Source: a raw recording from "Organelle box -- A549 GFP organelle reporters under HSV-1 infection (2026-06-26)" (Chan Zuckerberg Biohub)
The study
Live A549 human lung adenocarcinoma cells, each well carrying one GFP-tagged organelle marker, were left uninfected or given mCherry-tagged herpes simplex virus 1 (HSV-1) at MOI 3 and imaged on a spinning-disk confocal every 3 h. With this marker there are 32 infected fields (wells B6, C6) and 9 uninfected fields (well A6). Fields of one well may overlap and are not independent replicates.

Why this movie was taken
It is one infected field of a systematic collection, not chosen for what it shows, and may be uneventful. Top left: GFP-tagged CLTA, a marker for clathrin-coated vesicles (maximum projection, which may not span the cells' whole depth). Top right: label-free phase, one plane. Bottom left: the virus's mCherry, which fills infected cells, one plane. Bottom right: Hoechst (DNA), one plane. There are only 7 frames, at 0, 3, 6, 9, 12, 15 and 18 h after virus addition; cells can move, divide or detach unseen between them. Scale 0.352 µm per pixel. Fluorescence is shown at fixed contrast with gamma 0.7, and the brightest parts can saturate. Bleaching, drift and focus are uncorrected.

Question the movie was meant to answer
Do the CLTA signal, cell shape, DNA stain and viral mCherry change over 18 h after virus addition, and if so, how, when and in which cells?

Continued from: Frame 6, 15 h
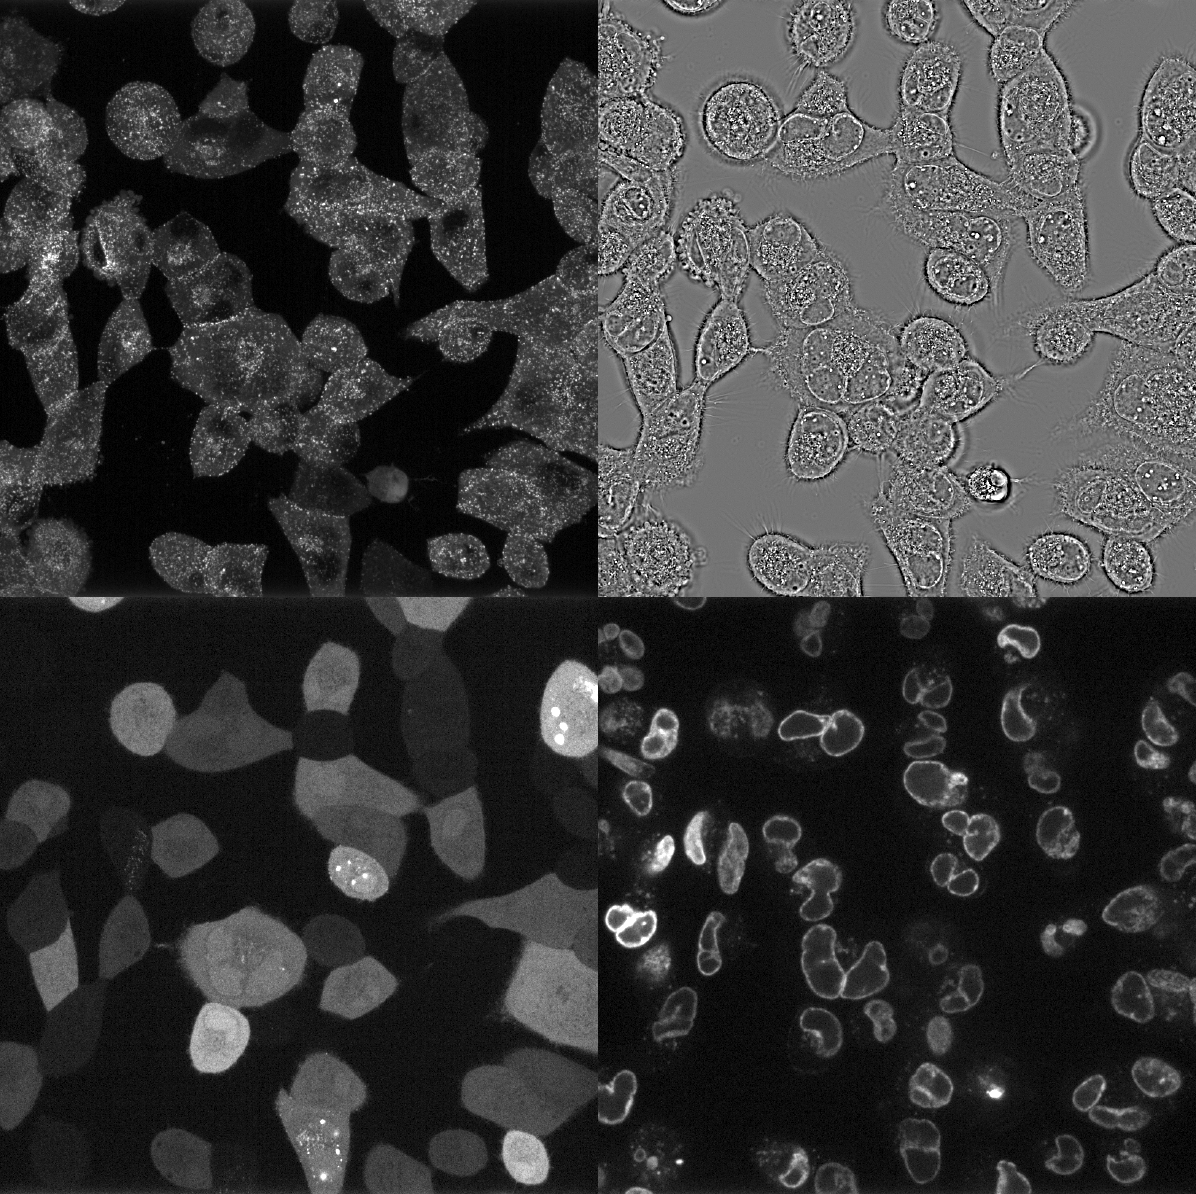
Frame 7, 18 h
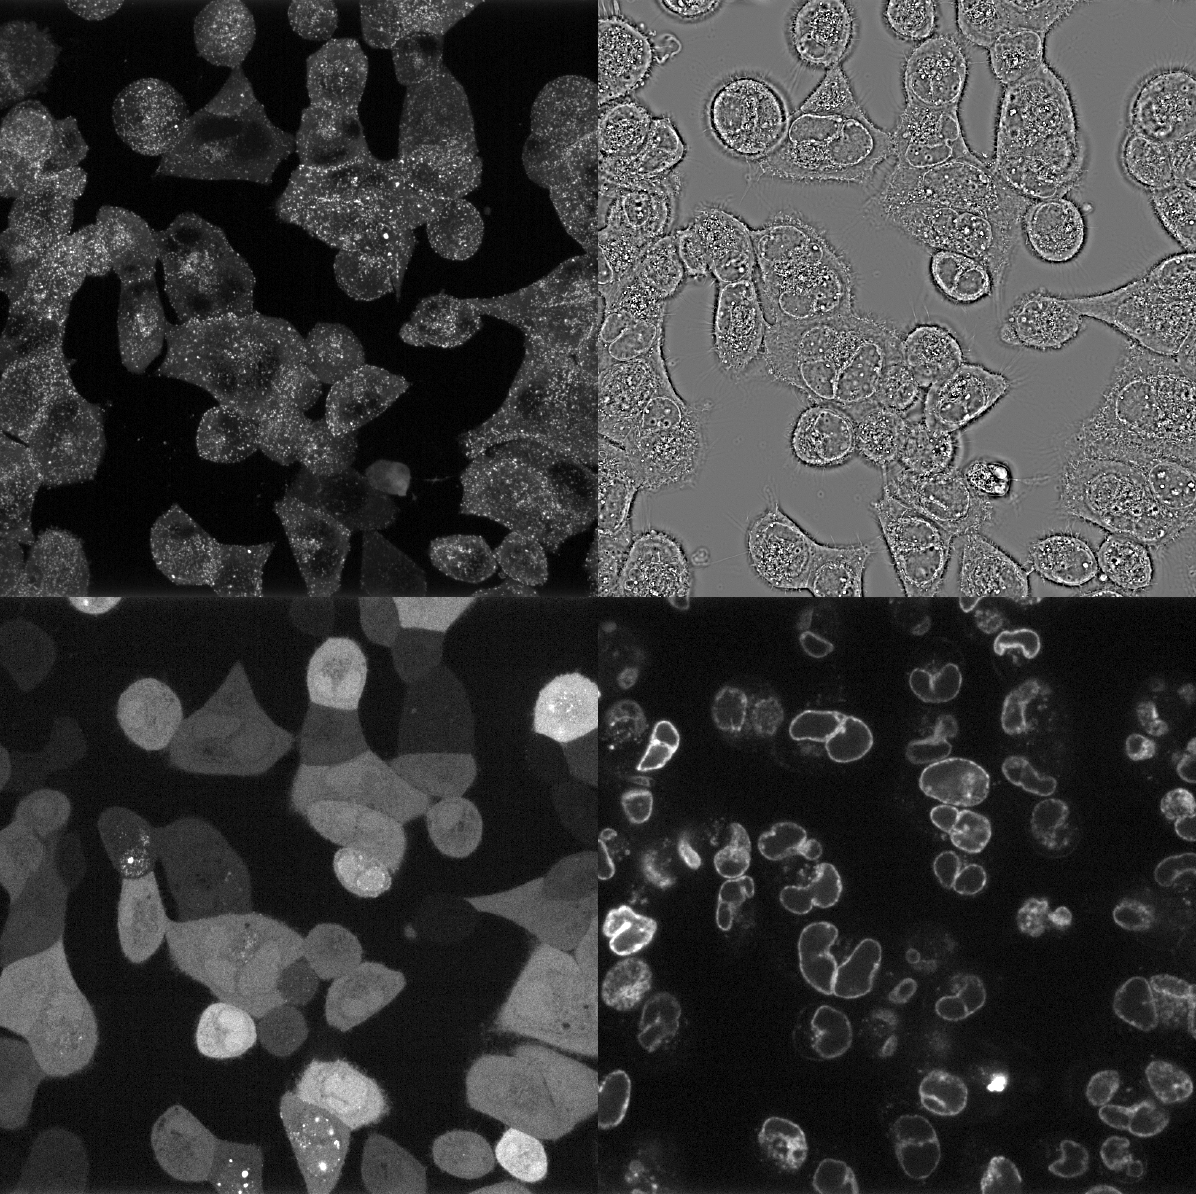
Late infection is still building, and one pair of infected cells has probably fused. A positive cell above the large binucleate one and its nearly dark neighbour are replaced by one broad outline holding both lobed nuclei. The clathrin-lined contact between them is gone, their granular organelles lie pooled between the nuclei, and mCherry is even and about half as bright while its total is nearly unchanged, as mixing of two cytoplasms would produce. HSV-1 glycoproteins on the cell surface can drive such fusion (PMC8472851), although movement within the 3 h gap is not excluded. At the left edge, a bright and a dim cell also give way to one evenly bright area, but with no dilution and about three times the total signal; new expression or overlap explains that at least as well.

Elsewhere, mCherry rises in many established positives and appears in more former negatives, so nearly all cell-covered area is now positive. One oval cell's large puncta shrink, so these deposits remain changeable.

The spherical cell now shows two rimmed nuclei, supporting lost focus rather than DNA breakdown at 15 h. A tapered positive cell has rounded too, yet others stay spread, and bare area holds at about 38%. Marginated chromatin persists widely, without general nuclear fragmentation.

Clathrin coats survive throughout. Some broad positive cells show large, bright puncta, but across the field these are no denser than in uninfected cells, so infection has not clearly enlarged coats. What remains lost is the compact juxtanuclear patch.

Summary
HSV-1 replicates in the nucleus and later uses TGN and endosomal membranes, where clathrin also builds coats, for envelopment. At 0 h the A549 cells formed a nearly continuous sheet with clathrin puncta and many compact juxtanuclear patches, and at 3 h bare area was still about 3%. Gaps opened to about 8% by 6 h, when mCherry was only just detectable in two or three cells, then to 29% by 9 h and 39% by 12 h, where retraction levelled off. mCherry was clear in about 15 cells at 9 h and rose cell by cell, filling nearly nine-tenths of the cell area by 15 h and still rising in many cells at 18 h. Over the same period, many nuclei changed from filled Hoechst staining to thin rims around dark interiors, probably because replication compartments pushed host chromatin outward. Clathrin coats persisted at a steady overall level, but most compact patches gave way to scattered puncta. Most cells stayed attached. The one clearly dead cell lacked detectable mCherry at 12 h, so its death cannot be assigned to infection.

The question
All four signals change. mCherry is absent at 0–3 h, barely visible in two or three cells at 6 h, clear at 9 h, and reaches most cells at very unequal levels by 15–18 h. Retraction begins between 3 and 6 h, is fastest between 6 and 9 h, and includes cells without detectable mCherry; some later respread. Hoechst margination is suggestive at 6–9 h and striking at 15–18 h, again not only in positive cells. Compact CLTA patches fall from about 45 at 0 h to 18 at 9 h and 11 at 18 h, while puncta and mean CLTA survive, so bleaching is unlikely; cell geometry and focus may contribute. Three uninfected fields do the opposite: they started sparser but closed their gaps, kept dividing, kept or gained patches and showed no comparable spread of rimmed nuclei. Two other infected fields repeat the infected pattern. This ties the changes to infection of the well, though all the controls come from one well, and not to reporter level cell by cell.

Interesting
1. Infected cells probably fuse. Between 15 and 18 h, a positive cell and its nearly dark neighbour became one outline with both nuclei, no clathrin-lined contact, and mCherry about half as bright with its total nearly conserved. Confidence is moderate; a second candidate at the left edge showed no dilution, and the large binucleate cell may have formed from two cells between 6 and 9 h. Imaging every few minutes with a membrane marker, with and without blocking gB or gH/gL, would test this.

2. Retraction spreads ahead of detectable mCherry in many cells. Gaps were opening at 6 h, when only two or three cells had a trace of reporter. Early viral proteins could be loosening adhesion, or reporter detection could simply lag. A link to infection is likely because uninfected sheets closed; the mechanism is a guess. UV-inactivated virus, with ICP4 staining at 3–6 h, would separate these.

3. mCherry deposits are reversible. Bright puncta grew in some cells but faded in the binucleate cell between 12 and 15 h, and shrank in an oval cell between 15 and 18 h. They could be aggregates or reporter in lysosomes. The change is fairly certain, although each panel is one plane; identity is a guess. Z-stacks with LAMP1 and capsid staining would help identify them.

